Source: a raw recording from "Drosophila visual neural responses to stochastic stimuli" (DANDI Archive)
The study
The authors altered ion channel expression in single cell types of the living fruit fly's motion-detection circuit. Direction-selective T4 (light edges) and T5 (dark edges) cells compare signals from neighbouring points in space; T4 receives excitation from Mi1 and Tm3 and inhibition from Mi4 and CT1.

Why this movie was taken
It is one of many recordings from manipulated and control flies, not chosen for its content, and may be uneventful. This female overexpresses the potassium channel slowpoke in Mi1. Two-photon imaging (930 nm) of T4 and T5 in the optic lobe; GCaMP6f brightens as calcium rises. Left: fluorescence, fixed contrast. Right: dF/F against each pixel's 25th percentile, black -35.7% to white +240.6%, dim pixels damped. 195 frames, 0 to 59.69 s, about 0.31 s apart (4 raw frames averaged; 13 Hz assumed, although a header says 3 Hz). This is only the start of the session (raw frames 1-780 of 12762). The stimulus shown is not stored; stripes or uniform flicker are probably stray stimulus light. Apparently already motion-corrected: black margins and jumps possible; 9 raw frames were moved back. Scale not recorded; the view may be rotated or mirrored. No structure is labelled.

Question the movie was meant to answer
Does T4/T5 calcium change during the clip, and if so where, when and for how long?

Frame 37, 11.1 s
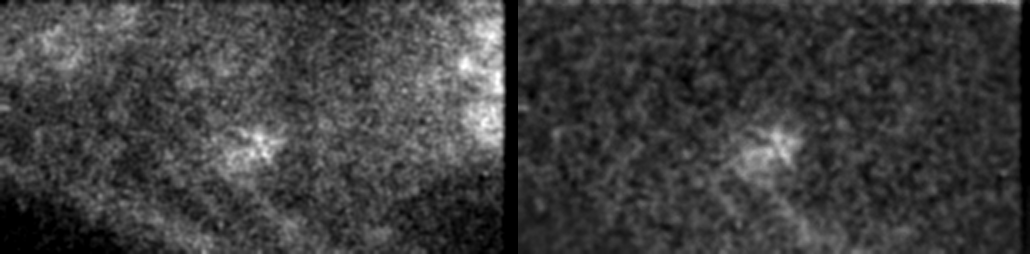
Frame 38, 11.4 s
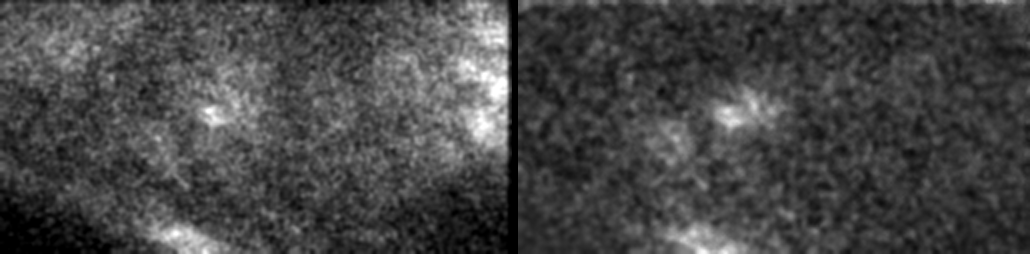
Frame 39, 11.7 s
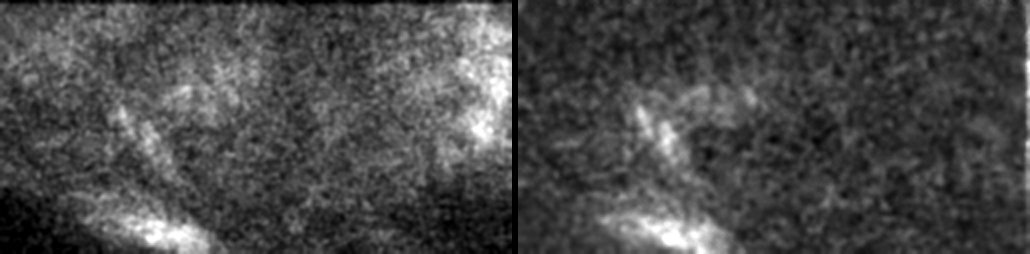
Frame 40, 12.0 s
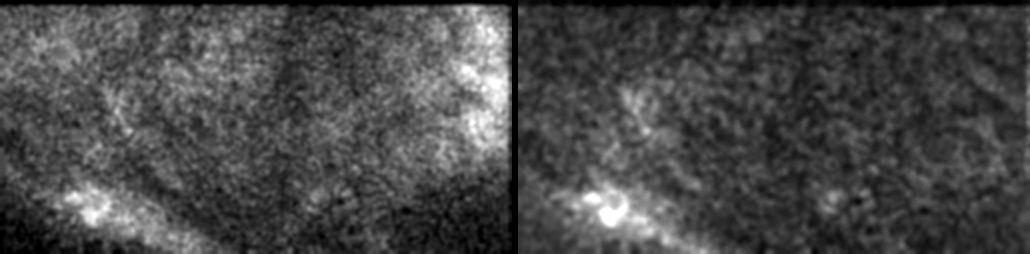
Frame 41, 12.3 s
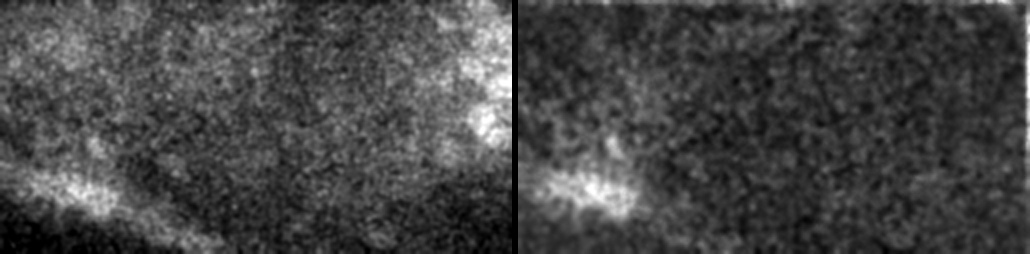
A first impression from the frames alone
The last strong episode appears to replay the first through the same arbors, about 48 s later. Seen: the branched cluster at 11.1 s (frame 37) and the one at 59.1 s (frame 193) occupy nearly the same place, each with a thin process running toward the margin. Activity then steps deeper and away from the bright end. The parallel streaks of 11.7 s and the bundle of 59.7 s also lie in nearly the same place and orientation, and the margin becomes strong in both. The two sequences are not perfectly in step: the 59.7 s frame combines features of 11.4 and 11.7 s. Inference: this is a second trial of one stimulus, so the five episodes may be four conditions (strong away, weak away, strong toward, weak toward) followed by a repeat. The notes treat the episodes separately and do not point out this reuse. If true, it recovers stimulus structure that the file does not store and allows trial-to-trial comparison within the fly.

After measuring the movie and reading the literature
The same visual stimulus returns after 48 seconds
The last burst of activity in this fly's motion-sensing cells follows the same path as the first, and the four other flies in which this could be tested, including two controls, agree on the interval of 48 seconds (one of them less firmly), so it is most likely the second showing of one moving-edge stimulus.

The decisive test, the stimulus log or the rest of the session, could not be run. What follows rests on six one-minute clips, one return per fly.

T4 and T5 cells are laid out as a map of visual space, so an edge crossing the screen should draw a moving trail of calcium, and showing it again should draw the same trail. In the first strong event the branched cluster lights up at 11.1 s, moves up and left, and gives way to the oblique neurites and then the margin. The last event does the same: frames 193, 194 and 195 match points 36.7, 37.5 and 38.5 of the first, r 0.74, 0.75 and 0.90. Of all testable lags, 156 frames (48 s) wins with mean r 0.63; outside its neighbours the best is 0.33. Rolling the pattern in space never exceeded 0.31; playing it backwards gave 0.13.

The other flies decide the meaning. The best lag is 156 or 157 in 5 of 5 flies where it can be tested, including two controls, though in one control, rec_15983413, this depends on the window. In the sixth fly the return falls after the clip. The order in which places respond agrees between events 1 and 5 in 5 of 5 flies, between 1 and 2 in 6 of 6, and between 3 and 4 in 6 of 6, and is opposite between 1 and 3 in 6 of 6. Timing shared by separate animals points to the protocol. So two forward sweeps, two backward sweeps and a return are seen. That they are light and dark edges is inferred from background level, in 5 of 6 flies.

Averaging, motion correction and baseline choice cannot explain it: both panels agree without my registration, and paired frames have independent noise. Excerpting cuts off the second half of the repeat.

The replay is not perfect. A patch on the right reaches 1.33 dF/F at frame 193 but at most 0.21 in the first event. A slight focus change is my preferred but untested cause; another stimulus along the same axis is less likely.

This is ordinary. The nearest paper opened, PMC10522332, sorts T4 from T5 by light and dark edges and averages repeats; another starts every T4/T5 recording with such edges. The source paper could not be opened. What remains is practical: the schedule can be read from the movies. It says nothing about slowpoke in Mi1, because two controls share it.

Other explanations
1. Different stimulus sharing direction (another polarity, speed or angle): for, the extra spot, and lag 117 is often close (rec_15983413 0.45 against 0.51); against, matched lag and speed and 0.63 against 0.33 in the main fly. About 0.05.
2. Spontaneous or movement-linked wave: against, shared timing and order across separate flies. About 0.01.
3. Processing artefact (averaging, motion correction, excerpting, copied frames): 4-frame averaging blurs timing by up to 0.3 s but cannot create a lag; per-pixel baseline in the right panel could not, since the left panel agrees; registration moves are at most 2.5 px (1x) in the main movie; paired frames have independent noise. Excerpting does cut the repeat short. Under 0.01.
4. For the extra spot only: small axial shift or changed state after the jump at 27-28 s; the right-hand baseline fell from 73.6 to 65.7 and event 1 had a black right margin. Untested.

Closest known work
Nearest: PMC10522332 (opened): two-photon imaging at 930 nm, 6-13 Hz; each T4/T5 ROI classed by its response to light versus dark edges; responses averaged over trials. Same: edge identification and repeats. Differs: the passages read give no order or interval.
PMC13211874 (opened): T4/T5 recordings always start with ON and OFF edges in four directions, 20 deg/s, for ROI selection, averaged over repetitions. Same: edge block first. Differs: different set-up; here one axis and a 12 s step.
PMC5047565 (opened): says T4/T5 axon tuning may conform to retinotopic organisation; no replay in the passages read.
PMC8371135 (opened): reliability across repeats; other cells and stimuli.
PMC5582866 (abstract only): T4 respond to brightness increments, T5 to decrements.
Left as new: only the schedule recovered from these clips (about 12 s step, 48 s return), a technical detail.

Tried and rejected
Results against the reading, or unused:
- rec_15983413: best lag 157 (0.51), but 156 alone ranks tenth (0.38), a time-reversed pairing reaches 0.50, and on the stored panel the best lag is 162 or 118 in 2 of 3 windows.
- rec_15982169: event 1 backwards 0.36 against 0.45 forwards, so its direction rests on the latency test (+0.57).
- Coarse event-pair image correlation did not separate forward from reverse in several flies (rec_15983150 events 1-2: 0.46 forward, 0.64 reverse; rec_15982432 events 1-3: 0.46 forward, 0.29 reverse). It lets a few frames slide freely; the latency test replaced it and agreed in all flies.
- Weak latency pairs: events 2-4 in rec_15983425 -0.03; 3-5 -0.09 and 4-5 +0.17 in rec_15982169.
- rec_15983425: lag-156 r 0.00, best lags elsewhere; its return is outside the clip, and its timing correlates weakly with the main fly (0.04).
- Extra activity off the 12 s schedule occurs in controls (for example rec_15983150 near frames 26, 103 and 184) and is unexplained.
- Luminance half-times scatter by several frames, not used.
- Second-to-first amplitude slopes vary (main 0.46-1.18; rec_15983413 0.04-0.30), so no adaptation claim.

